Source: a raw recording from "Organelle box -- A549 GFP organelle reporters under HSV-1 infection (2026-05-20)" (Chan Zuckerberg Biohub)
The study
The archive films live A549 human lung adenocarcinoma cells, each well carrying one GFP-tagged organelle marker, either uninfected or given mCherry-tagged herpes simplex virus 1 (HSV-1) at MOI 3. With this marker there are 15 infected fields (well B3) and 9 uninfected fields (well A3).

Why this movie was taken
It is one infected field of that collection and was not chosen for what it shows. Top left: GFP-tagged LAMP1, a lysosome marker, as a maximum projection that may not span the cells' whole depth. Top right: label-free phase reconstructed from brightfield, one plane. Bottom left: viral mCherry, which reports infected cells, one plane. Bottom right: Hoechst (DNA), one plane. Spinning-disk confocal, 0.349 µm per pixel; 8 frames at 0, 3, 6, 9, 12, 15, 18 and 21 h after virus was added. Cells can move, divide or detach unseen between frames. Fluorescence is reduced in size and shown at fixed contrast with gamma 0.7; the brightest parts can saturate. Bleaching, drift and focus are not corrected. Fields of one well may overlap and are not independent replicates.

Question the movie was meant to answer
Do the LAMP1 signal, cell shape and layer, nuclei and viral mCherry change over 21 h after virus is added, and if so when and in which cells?

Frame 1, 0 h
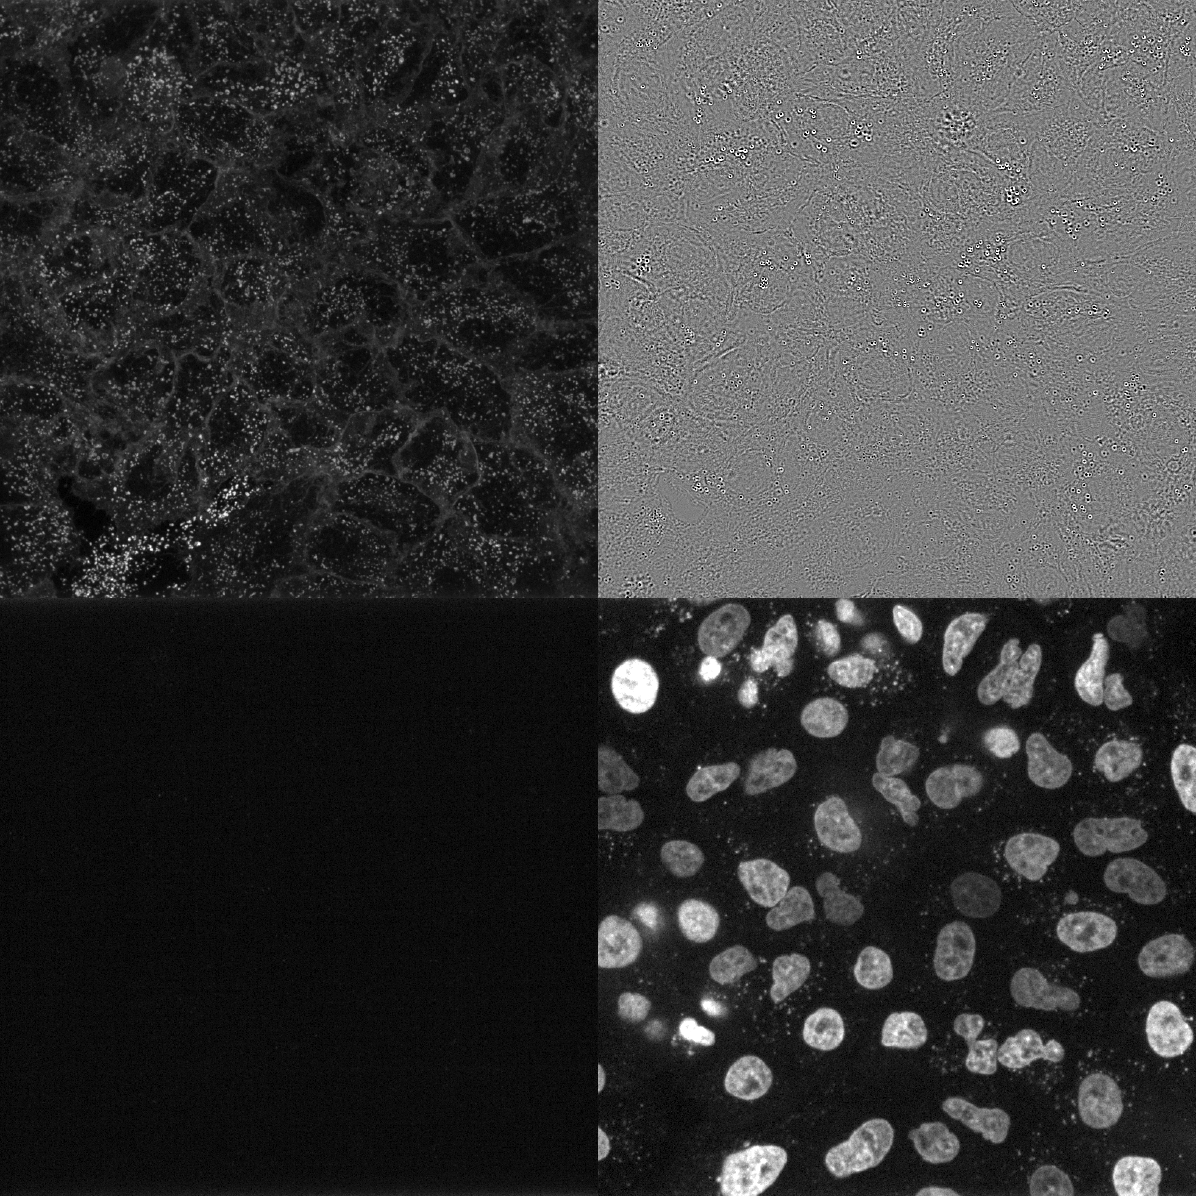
The cells are A549 lung carcinoma cells in a nearly closed sheet, and at 0 h their lysosomal system looks like that of uninfected cells. LAMP1 is a heavily glycosylated protein of the late endosome and lysosome membrane. New copies travel from the Golgi, some by way of the cell surface, so its signal maps degradative compartments plus a small surface pool. Here it marks hundreds of separate puncta per cell, spread through the cytoplasm around dark nuclear areas, with faint outlines where neighbours meet. One cell near a small gap carries brighter, denser puncta, probably from higher tagged-protein expression or a larger lysosome load.

HSV-1 is known to deliver its DNA to the nucleus, replicate there, and then use Golgi and endosomal membranes for envelopment, so the experiment tests whether lysosomes, nuclei and adhesion change as that programme runs. No cell shows viral mCherry yet, as expected before viral gene expression; this does not tell us which cells have taken up virus.

Most nuclei are oval or lobed with textured chromatin and darker areas that are probably nucleoli. A few small, very bright nuclei suggest dying cells already present, a baseline that later death must exceed. In phase, cells are flat and spread, with refractile granules that may be lipid droplets.

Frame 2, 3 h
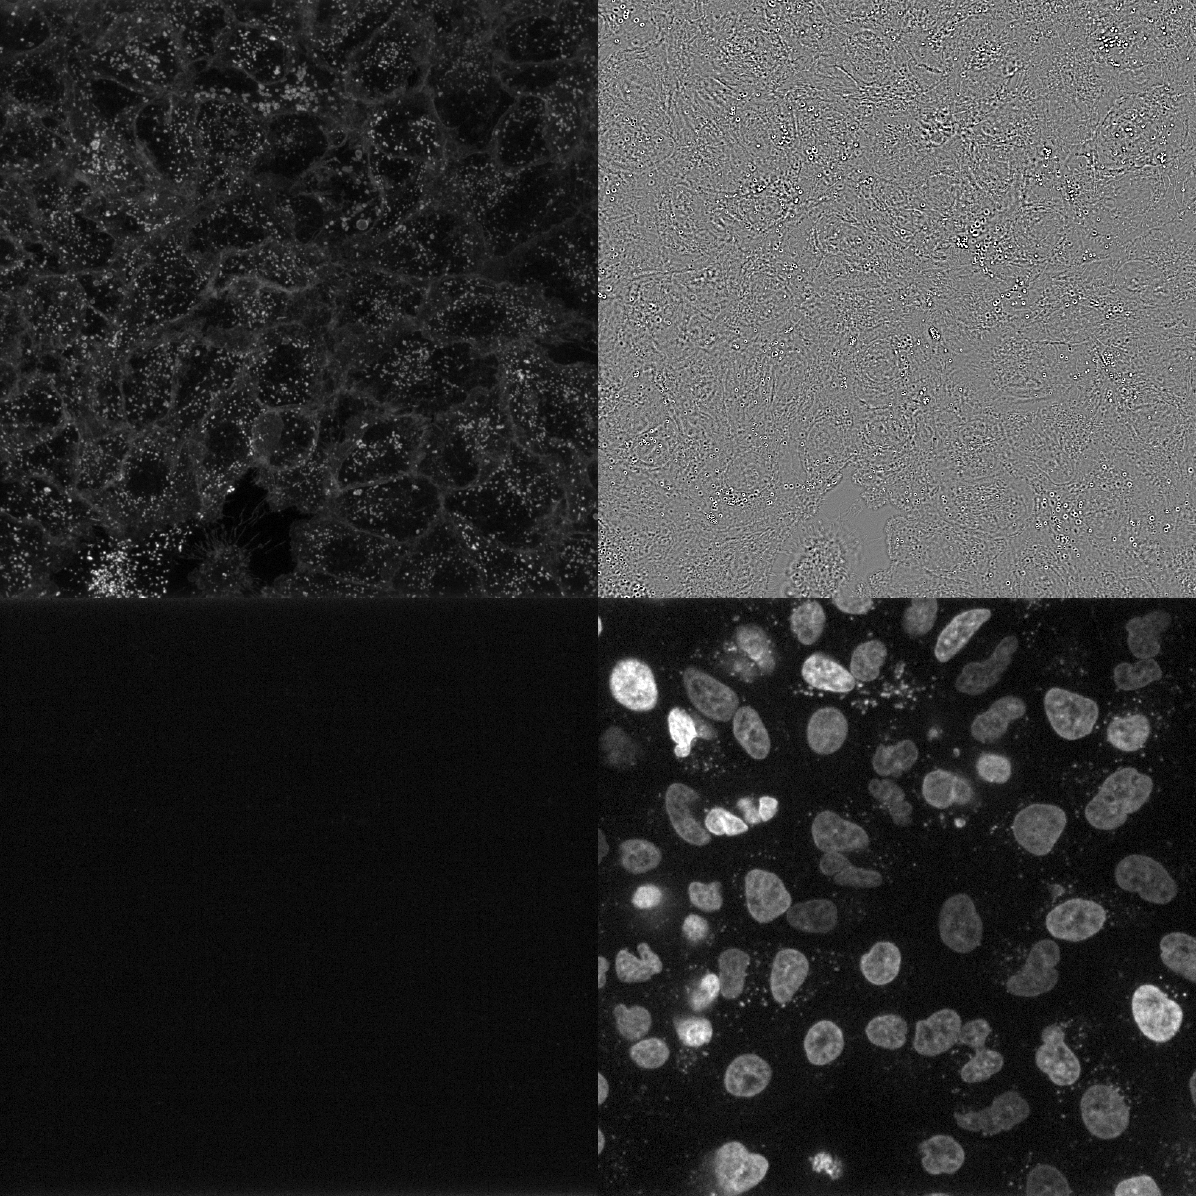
The sheet is still in the silent phase of infection: no cell has visible viral mCherry, and lysosomes remain separate LAMP1 puncta. In other HSV-1 infections, immediate-early genes are already active by 3 h, so darkness here may mean only that tagged protein has not accumulated.

The clearest event is local. At the edge of the small gap, a cell has pulled in its margins, leaving thin LAMP1-outlined retraction fibres anchored across the widened space. Its DNA is a compact, irregular clump without a smooth nuclear border, so it is probably entering mitosis, when cells round up but stay tethered; early apoptosis is the alternative. The gap therefore need not be viral damage.

Elsewhere neighbours stay in contact, and nuclei have shifted as cells crawl. Many stain more weakly with Hoechst, which dye loss or bleaching could explain without chromatin change. Cytoplasmic Hoechst specks beside one upper nucleus overlie a LAMP1 cluster, probably dye trapped in acidic lysosomes.

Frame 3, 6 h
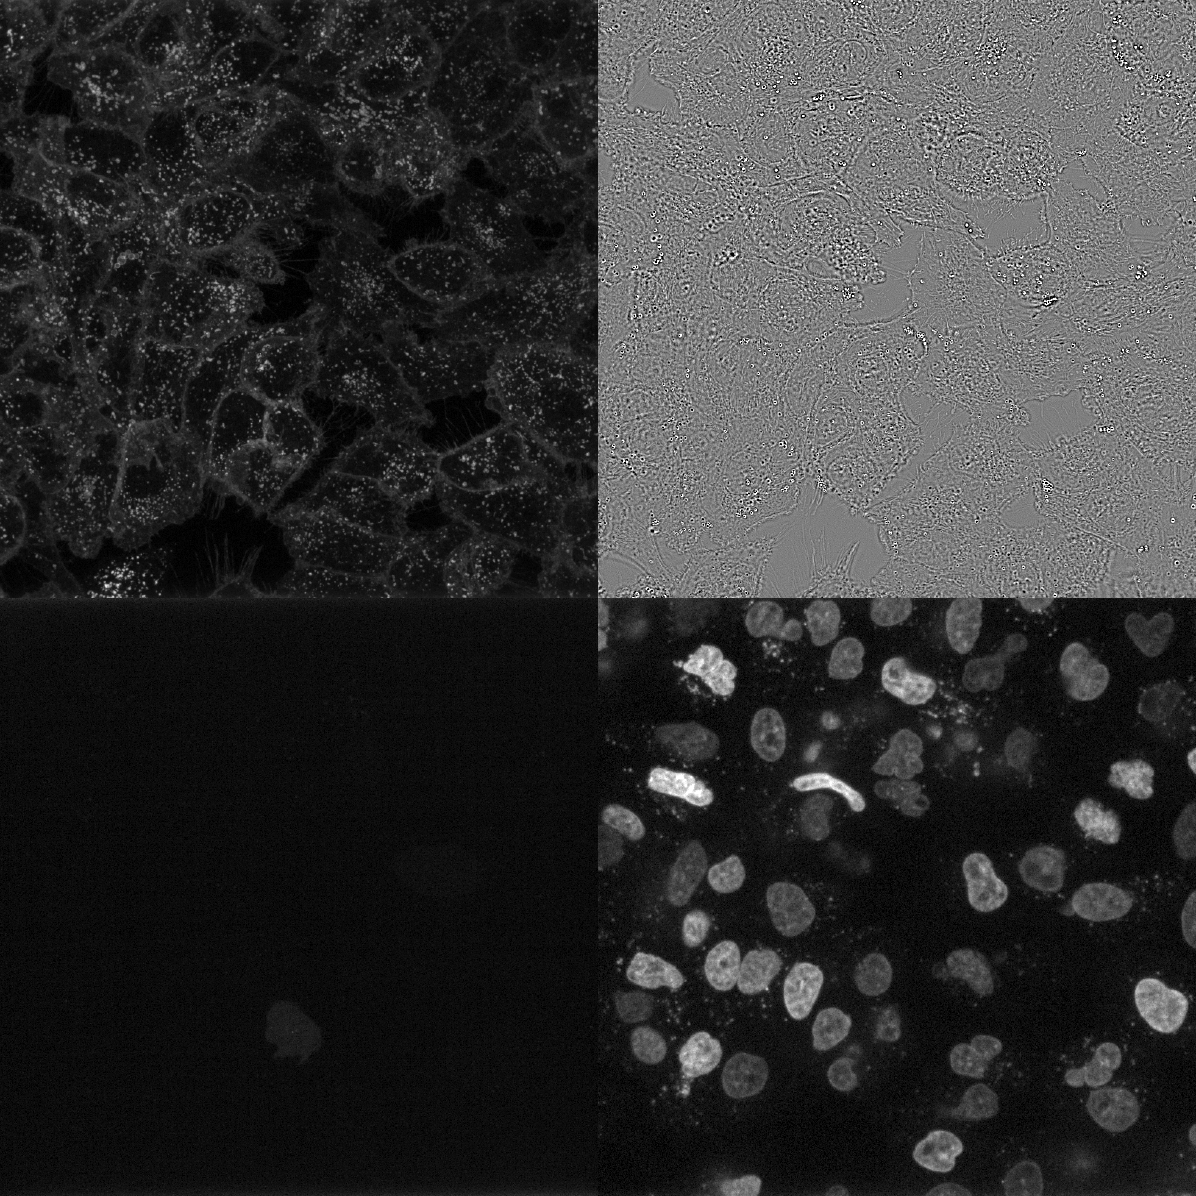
The infection has become visible, and the sheet is losing cohesion. One cell now has faint viral mCherry, within a cluster of cells with bright LAMP1 outlines, and a second, oval cell beside a new gap is weaker but clearly above background. Viral gene products are therefore accumulating at different rates in different cells.

Neighbours have pulled apart at many places, and bare area has grown from about 3% to 10% of the field. Long LAMP1-lined retraction fibres span it, showing that margins withdrew while adhesions held. Most cells bordering these gaps lack visible mCherry. Two uninfected fields imaged the same way were closing their gaps over these hours, so imaging stress alone is an unlikely cause; early viral remodelling of actin and junctions, below reporter detection, is more plausible but not shown. The widespread retraction makes the earlier retracting cell less specific to mitosis, and its fate is unclear.

Several bright nuclei are bent, lobed or crumpled, probably squeezed as cells contract, though early death is possible. Lysosomes remain separate puncta, so adhesion has changed before any obvious lysosomal reorganisation.

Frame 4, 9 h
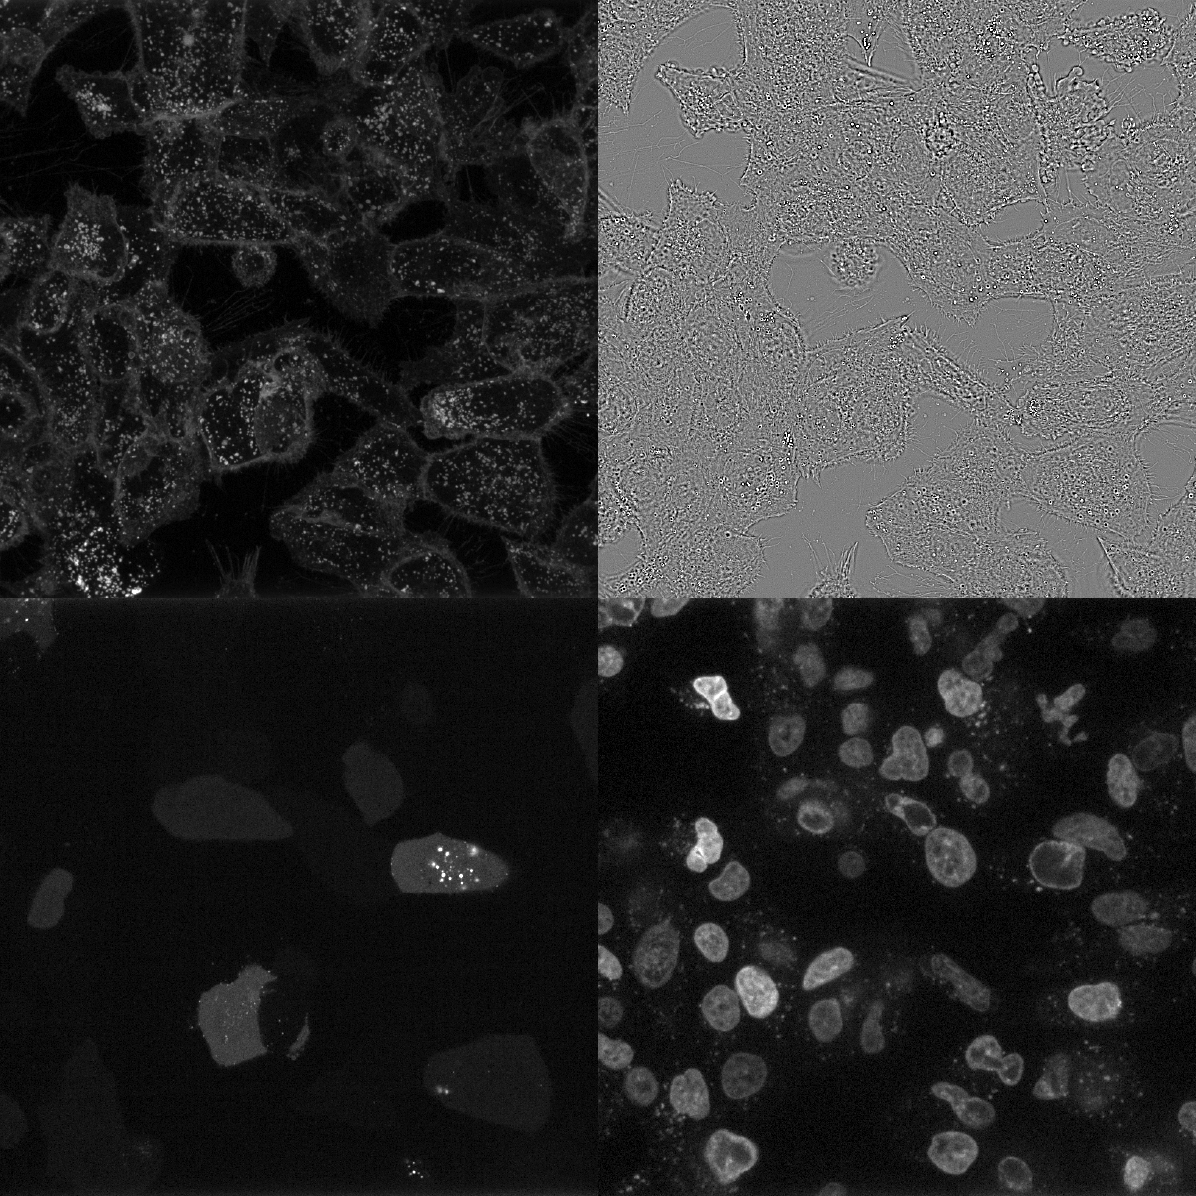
The infection has moved into a late-looking nuclear stage in the most advanced cells. The oval cell that was dim at 6 h is now spindle-shaped and is probably the one showing strong viral mCherry with bright foci over its nucleus. Its DNA has been pushed into a thin rim around a dark interior, as expected when an HSV-1 replication compartment expands and marginates host chromatin (PMC6832731). The foci could be sites of viral protein or capsid assembly, but the tagged protein is not specified. Two nuclei with darker centres, in or near mCherry-positive cells, may be at a similar stage.

At least ten more cells now express mCherry, at very different levels, so the infection is spreading through the layer but remains asynchronous. Gaps have widened to over a fifth of the field, one mCherry-dark cell has rounded up, and another has shrunk around ribbon-like, fragmented DNA, probably dying. Retraction therefore still does not track reporter level.

Most mCherry-positive cells keep separate LAMP1 puncta, little different in size from those of dark cells, so nuclear remodelling precedes any clear lysosomal change. One mCherry-dark cell has lysosomes clustered at one end.

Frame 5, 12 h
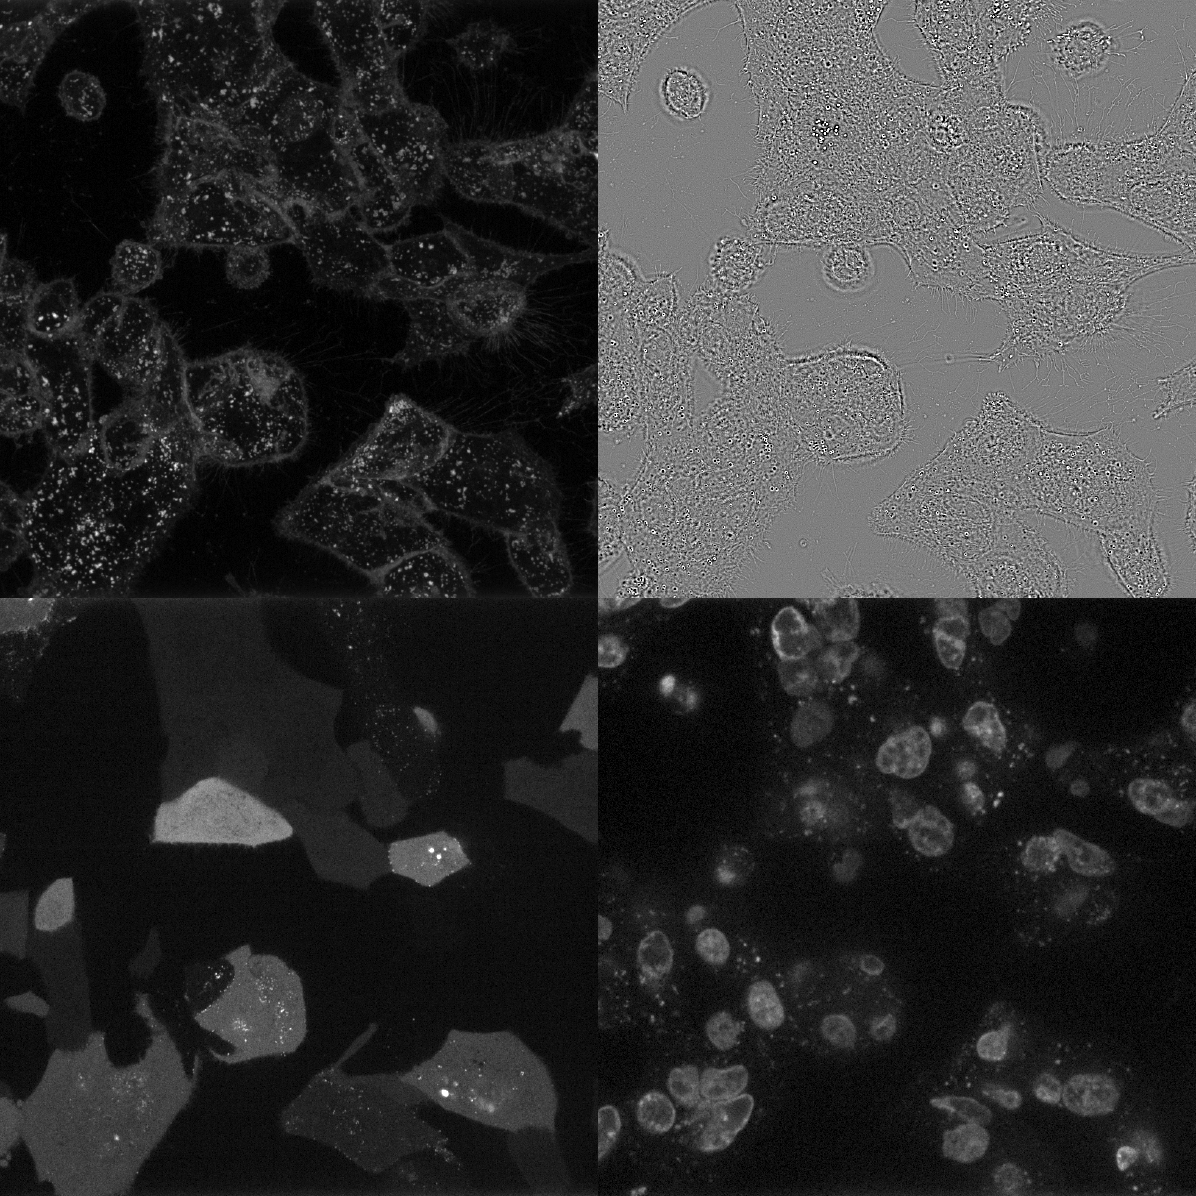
Infected cells now probably fuse as well as retract. Two broad areas of nearly uniform mCherry, one at the upper edge and one near the lower corner, each enclose a cluster of four or five nuclei, and no clear LAMP1 border separates those nuclei. That fits syncytia, which viral gB, gD and gH/gL can produce when expressed at the cell surface; tightly overlapping cells are the alternative. Sharing cytoplasm would spread mCherry, so recruitment there need not mean new infection.

Viral expression has risen in many cells but remains uneven. The early spindle-shaped cell has shrunk and keeps fewer foci; its nucleus no longer shows the clear rim, through collapse or a focal change. A nearly mCherry-dark cell carries fine mCherry specks, possibly virus particles, and sparse puncta edge a few other cells.

Bare areas have expanded to nearly two fifths of the field. Two cells that were spread over bright, bent nuclei have probably rounded around compact DNA pieces. They may be dying, but both keep an intact outline and LAMP1 puncta, so loss of adhesion alone is possible.

LAMP1 remains punctate. Puncta have coarsened in the upper probable syncytium, the first hint of lysosomal change. The lower one also has coarse puncta, but it lies where a cell had large puncta from the start, so shared contents could explain them.

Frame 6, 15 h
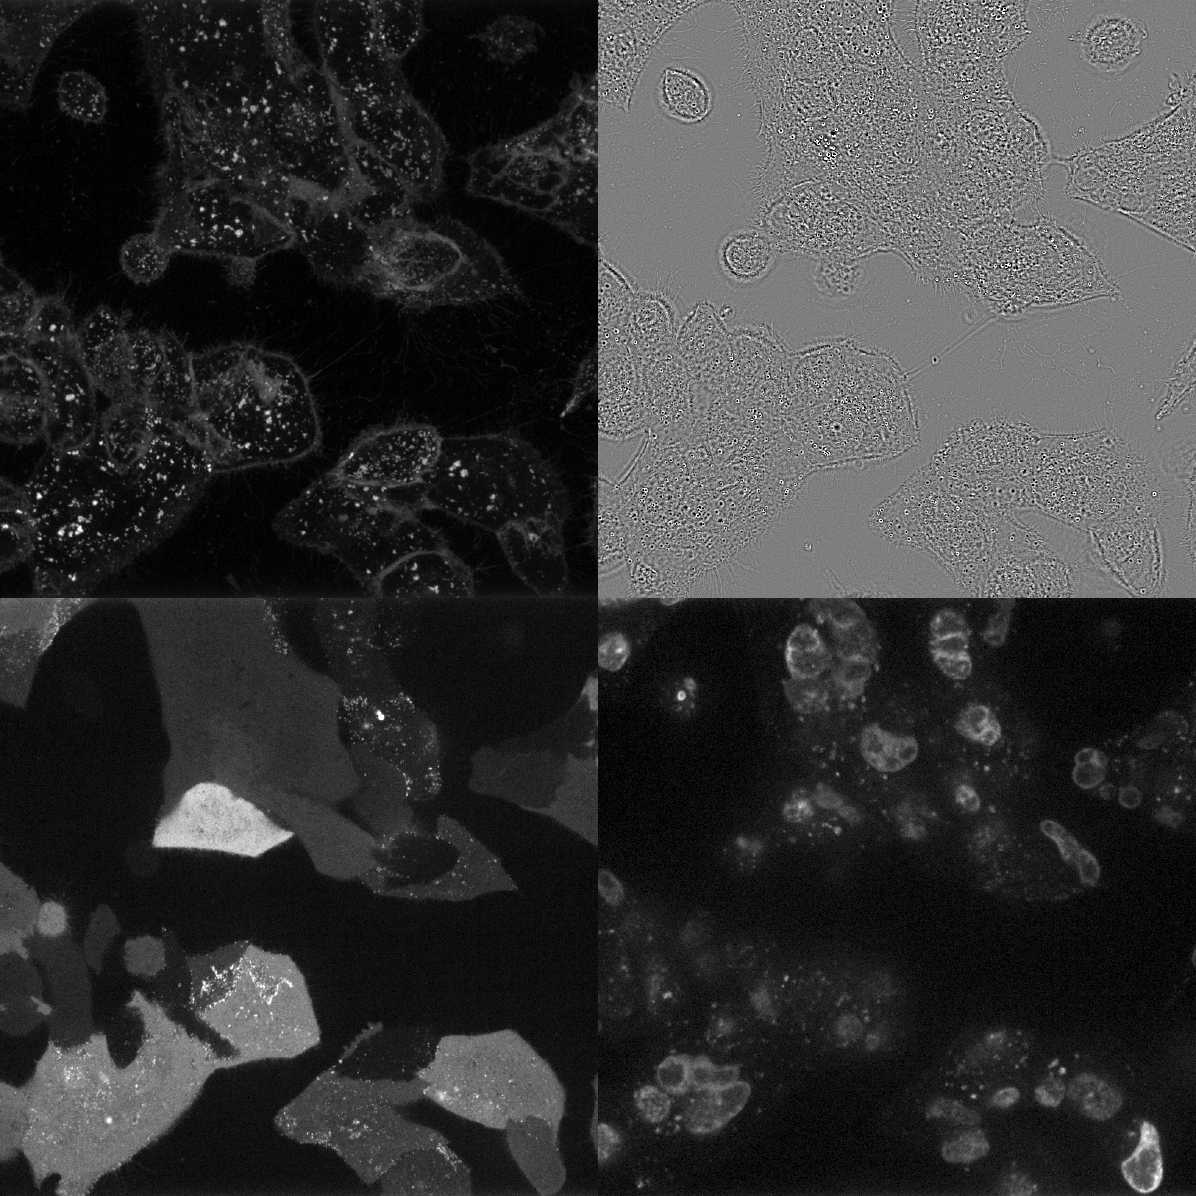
Infected cells are probably moving more virus particles to their contacts. mCherry puncta, sparse at a few margins at 12 h, have become dense jagged rows where the large lower-central cell meets its neighbour. They also line the margin of the upper cell that had only fine specks at 12 h, which now carries large foci over its nucleus too. HSV-1 gE/gI is known to promote delivery of virions to junctions for cell-to-cell spread (PMC8704881); clustered viral glycoprotein vesicles are the alternative.

The early spindle-shaped cell is no longer a separate bright body. A broader, dimmer mCherry cell fills its place, around an oval mCherry-dark cell outlined by LAMP1. It covers roughly twice the area at about a third of the brightness, so the total mCherry in the plane has fallen only modestly. Fusion with a dark neighbour would dilute the reporter this way, but lysis plus a neighbour's own expression is possible. One very bright cell still keeps a sharp border with the upper syncytium, so fusion is selective.

More nuclei show thin Hoechst rims around dark interiors, consistent with spreading replication compartments; blurred nuclei in the left island may be defocused. LAMP1 puncta are coarser in both probable syncytia, strengthening the lysosomal change, perhaps through lysosome fusion or clustering.

